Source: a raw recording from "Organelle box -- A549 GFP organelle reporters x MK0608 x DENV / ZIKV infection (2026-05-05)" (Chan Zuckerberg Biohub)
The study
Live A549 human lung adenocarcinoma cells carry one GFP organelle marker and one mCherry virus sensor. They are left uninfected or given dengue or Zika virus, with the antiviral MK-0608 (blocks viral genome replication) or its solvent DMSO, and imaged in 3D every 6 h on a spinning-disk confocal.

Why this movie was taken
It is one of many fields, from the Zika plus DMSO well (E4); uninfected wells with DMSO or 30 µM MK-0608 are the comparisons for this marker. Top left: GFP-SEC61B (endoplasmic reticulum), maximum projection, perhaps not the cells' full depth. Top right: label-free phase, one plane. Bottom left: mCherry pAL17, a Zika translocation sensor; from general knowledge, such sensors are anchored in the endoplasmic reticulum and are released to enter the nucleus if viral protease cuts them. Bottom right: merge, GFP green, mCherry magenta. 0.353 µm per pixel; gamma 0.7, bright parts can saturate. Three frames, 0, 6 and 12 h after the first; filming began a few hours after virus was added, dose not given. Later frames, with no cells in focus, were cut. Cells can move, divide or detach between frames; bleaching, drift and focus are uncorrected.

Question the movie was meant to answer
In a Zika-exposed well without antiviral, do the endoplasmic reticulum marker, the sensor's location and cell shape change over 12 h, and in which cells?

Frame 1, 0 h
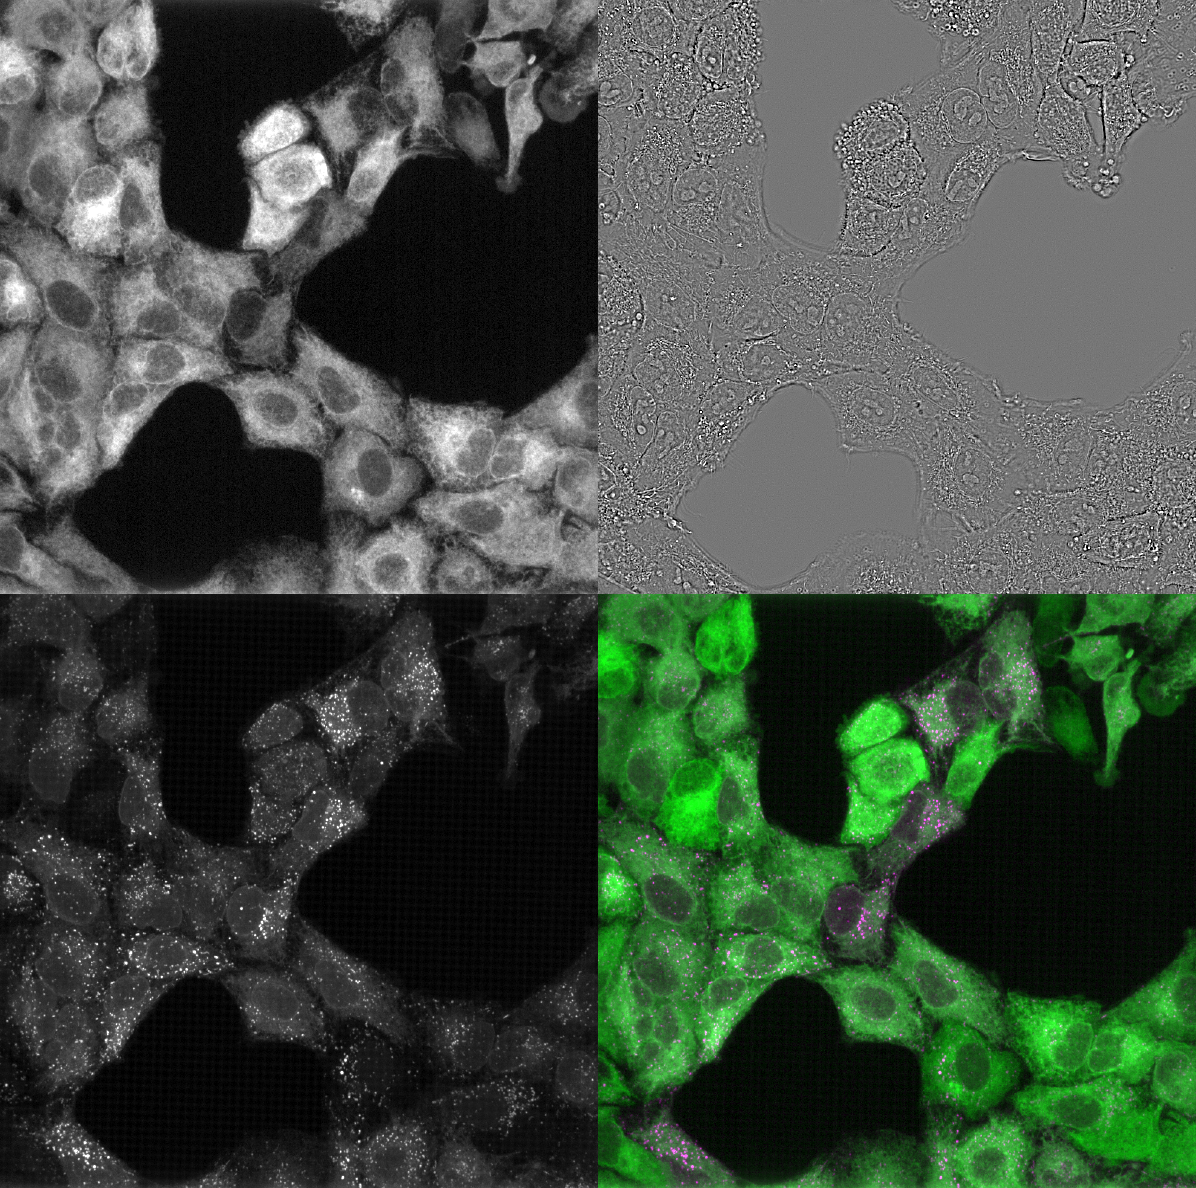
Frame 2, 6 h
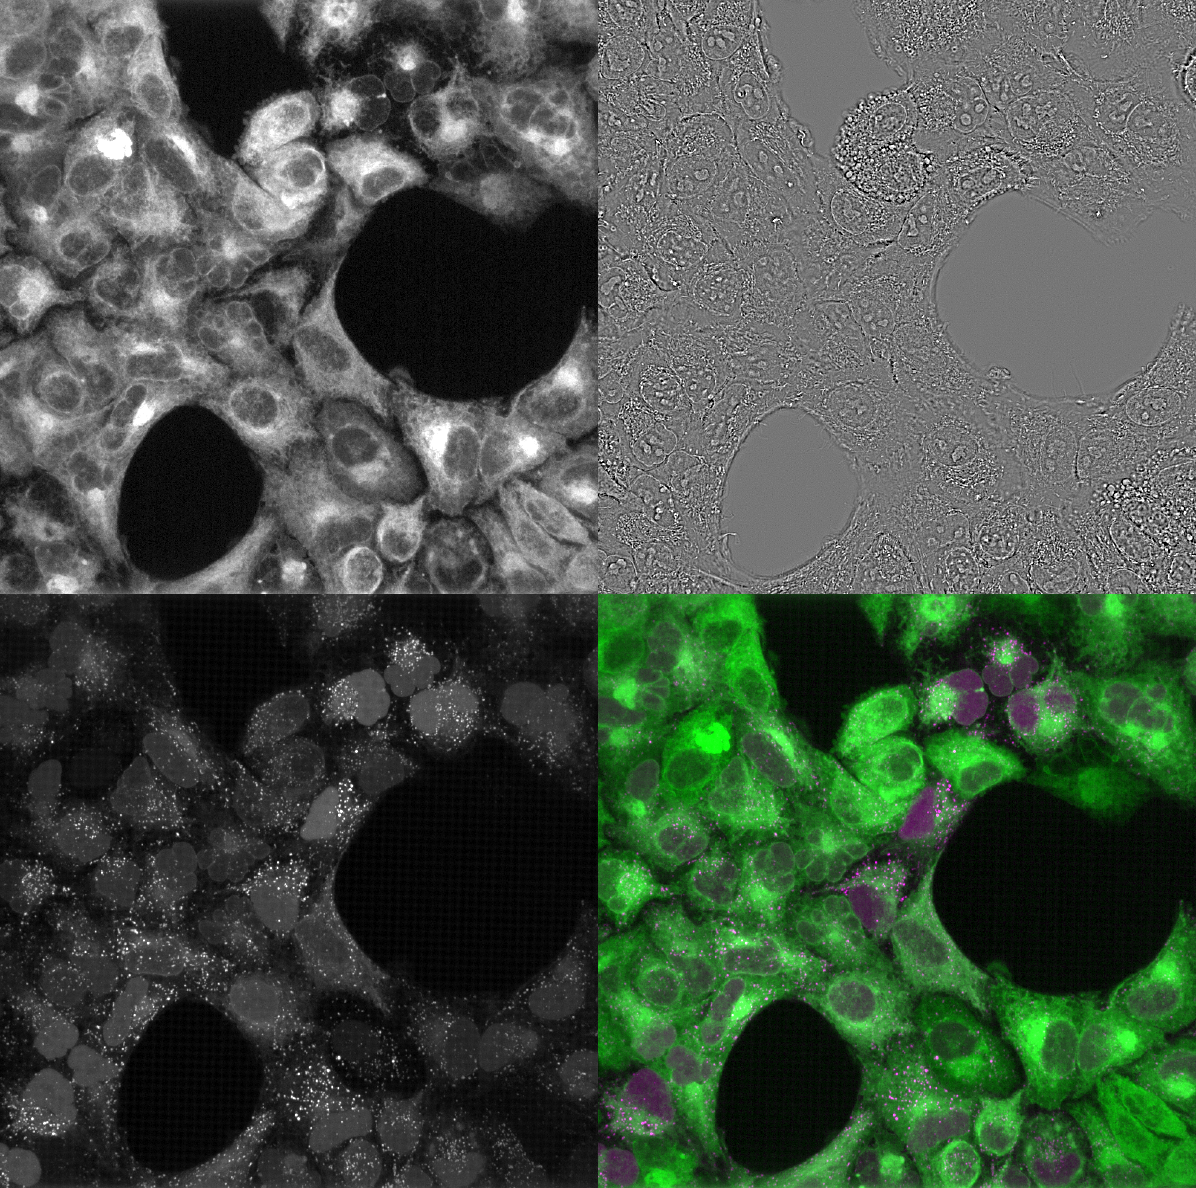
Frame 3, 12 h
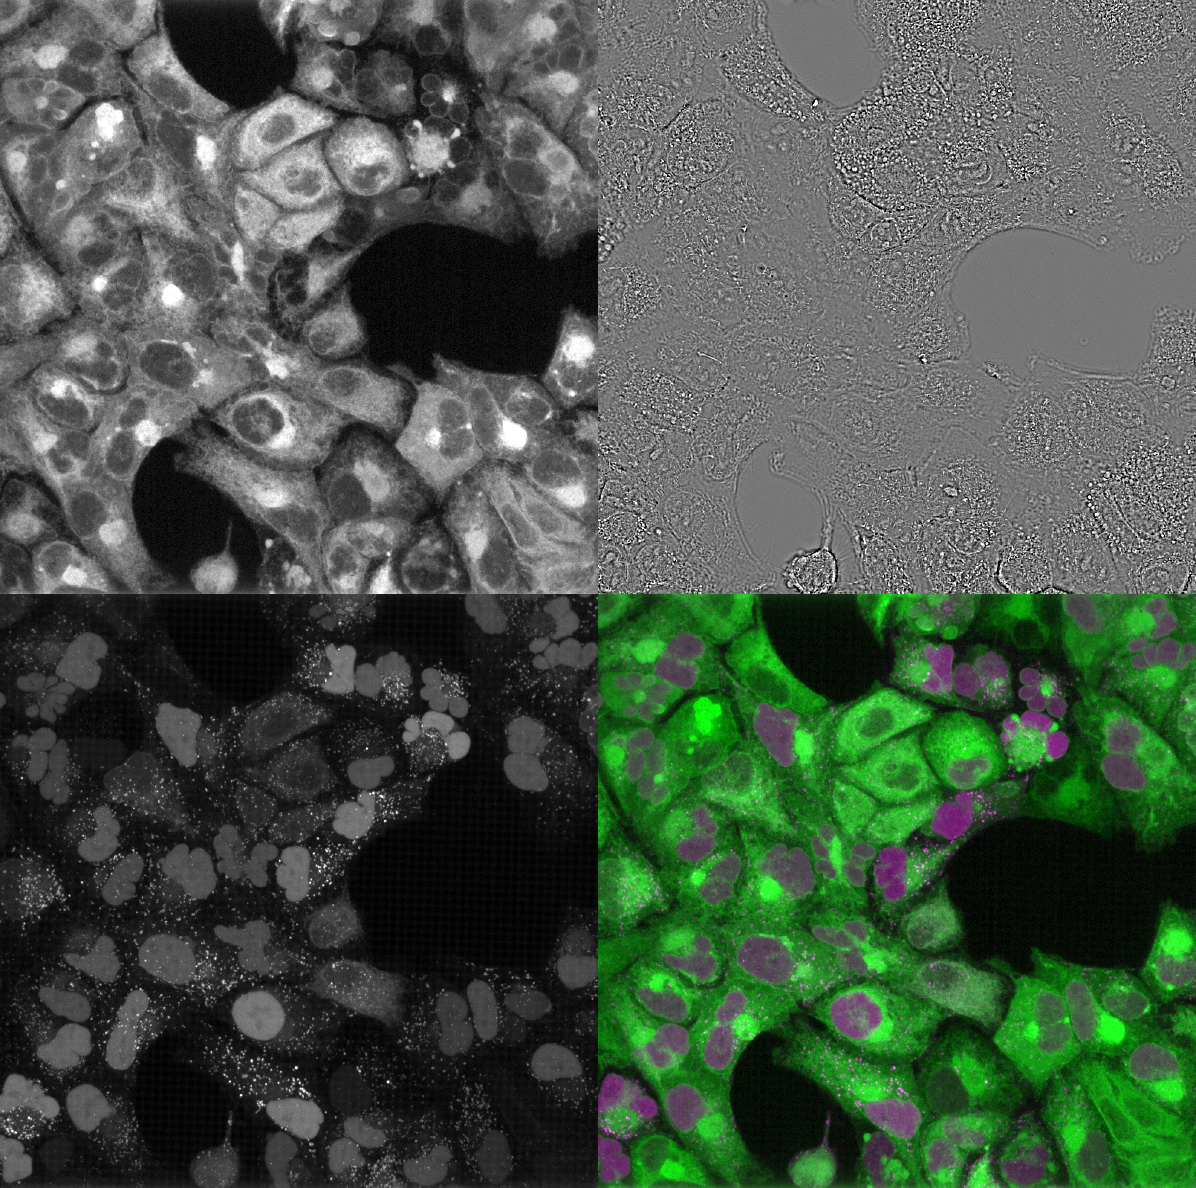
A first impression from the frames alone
Cells that do not respond form two patches, both coarsely granular in phase from the first frame. Seen: the phase image over the bright trio is packed with coarse granules at 0, 6 and 12 h, while most of the sheet is smooth. A second granular patch lies at the lower right. The narrow cells there also seem to keep spread ER and show no obvious nuclear sensor at 12 h. The notes treat the trio as a SEC61B expression oddity and do not mention its phase texture or a second patch. Inference: a pre-existing state (thicker or more crowded cells, or cells rich in lipid droplets or vesicles) may predict late or absent protease activity. Known: flaviviruses use lipid droplets and ER lipids, so such a state could matter. The phase image is one plane, so height and focus alone could make cells look granular.

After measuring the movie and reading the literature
Grainy texture does not reliably mark non-responding cells
In one field of Zika-exposed lung cells, 6 of 9 cells that showed no infection response by 12 hours sat in two grainy-looking patches, but across four fields 25 of 40 of the grainiest cells did respond, and similar grainy cells occur without virus, so grainy texture is at most a weak sign of a non-responder.

The tests that would name a cause (height from the 3D stack, lipid or surface stain, viral antigen) could not be run, and timing and 18 h fate were not tested. What follows is association only, in four fields of one well.

Most cells in this Zika-exposed field respond within 12 h: the sensor fills the nucleus and ER gathers beside it. The first reader noted that non-responders form two patches, both coarsely granular from the start. Six of nine non-responders among 51 nuclei do lie in those patches.

The trio part holds. Its two upper cells carry round granules at all three times, at the 82-96th percentile for coarse texture, and their sensor stays out of the nucleus. The lower trio cell is less granular, most clearly at 6 h. The second patch is weaker: texture at 0 h covers a small area, and its two narrow cells carry almost no sensor (8-19th percentile at four of five points), so an absent nuclear signal says nothing about protease. Their ER does stay spread. A neighbour in the same patch responds.

In this field non-responders were more granular at 0 h (7 of 13 top-quartile cells against 2 of 38; AUC 0.80, p=0.006). Without sensor-poor cells AUC is 0.73, p=0.07; with the trio region as one unit it is 0.56, a test too small to decide anything. In the other three Zika fields it was 0.46, 0.64 and 0.51 (pooled 0.53, p=0.62). All ten of the most granular cells in E_4_12 responded, mostly one cluster; this meets the first reader's refuting condition in that field. Against me, 15 of 40 granular cells in all four fields failed to respond, against 21 of 117 others (AUC 0.61, p=0.046; clustered interval 0.49-0.73). A weak link may exist; a reliable predictor does not.

The texture occurs without virus in both uninfected movies opened. In the DMSO field compact cells with lobed ER edges carry the spheres and have fewer as they spread. Surface folds or blebs, known in rounded cells (PMC4807848), are my inference; lipid droplets and focal height are not excluded, since phase is one plane and GFP a projection.

The record has no paper. The nearest study opened, PMC5850402, follows the same virus and reporter logic in A549; the passages read do not compare texture with response. Nuclei were hand-picked, calls audited unblinded, and cells back-traced across 6 h gaps. The observation is partly right; the proposed predictor is not supported.

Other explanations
1. A pre-existing thick or crowded state modestly delays or prevents response. For: 15 of 40 granular cells fail to respond, against 21 of 117 others; main field AUC 0.80; E_4_7 leans the same way (0.64). Against: 0 of 10 in E_4_12 fail; other three fields pooled 0.53. About 20%. Delay was not tested: response was scored only at 12 h.
2. Lipid-droplet- or vesicle-rich cells resist. For: round bright granules. Against: similar texture without virus, granules at lobed edges, which argues for surface structures but does not exclude droplets. No stain. About 5%.
3. Focus or height alone makes the texture. For: one plane; the sheet point falls from 6.7 to 4.3 between 0 and 12 h with no known change of state. Against: neighbours in one frame differ sharply. About 10% as the whole cause, likely a contributor. Needs the 3D stack.
4. Sensor dropout. Shown for the 2 narrow cells, probable for (165,60). Does not explain their spread ER or the sensor-bearing trio.
5. Texture as a result of infection. Against for the trio: present at 0 h, and seen in uninfected cells. For late texture: in E_4_5 responders were the more granular cells at 12 h (AUC for non-responders 0.12, p=0.001).

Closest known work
Nearest: PMC5850402 (opened, passages). A549, Zika, protease-cleaved nuclear reporter, live imaging with DIC, fraction of responding cells counted. What is left as new here is only the comparison of prior phase texture with response, and its result is mostly negative.
PMC9640912 (opened, passages): ER-anchored protease reporter with ER marker, dengue in U2OS; no link to prior texture in the passages read.
PMC10754076 (opened, passages): Zika gathers ER into perinuclear masses, like the responders here.
PMC13288479 (opened, passages): asymmetric replication clusters in A549; background.
PMC4807848 (opened, passages): rounded cells store excess surface in bleb-like protrusions; CHO cells in the passages read, no virus.
PMC5676043 (abstract only): cell-cycle-related state correlates with HSV-1 success; same idea, other virus and measure.
PMC2760139, PMC12621716 (abstracts only): lipid droplets support flaviviruses, so droplet-rich cells would not obviously resist.

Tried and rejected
Broad-band granularity map did not discriminate; a coarse band-pass did. Automatic nuclear masks merged ER masses and cytoplasm; replaced by hand-picked nuclei. The N/C cut of 1.8 misclassified cells (a bright converted giant nucleus, one trio cell), so calls were audited by eye in a gallery, not blind to location, only for N/C below 3.2; 11 ambiguous or misplaced picks were excluded. First sensor-negative filter wrongly dropped converted cells, corrected in a check. Blob diameters hit the minimum fitted scale and phase-GFP correlations (0.02-0.18) were uninformative; neither is used.
Opposed to my reading: main-field AUC 0.80; four-field p=0.046; the 1.4 cut in a check (p=0.011); E_4_5 unaudited 0 h AUC 0.67-0.69 (p=0.07-0.09), which became 0.51 after the audit.
Not run: 18 h fates and timing of response (call budget).
Could processing produce it? GFP is a maximum projection and phase is one plane, so height and focus can change texture between cells, and overlapping cells can mix nuclear and ER signal; gamma and reconstruction alter absolute texture values. They are unlikely to create the neighbour-to-neighbour contrast or the trio's excluded nuclei, but could shift the association. Back-tracing moves 9-21 px per 6 h; identity is uncertain in crowded areas.

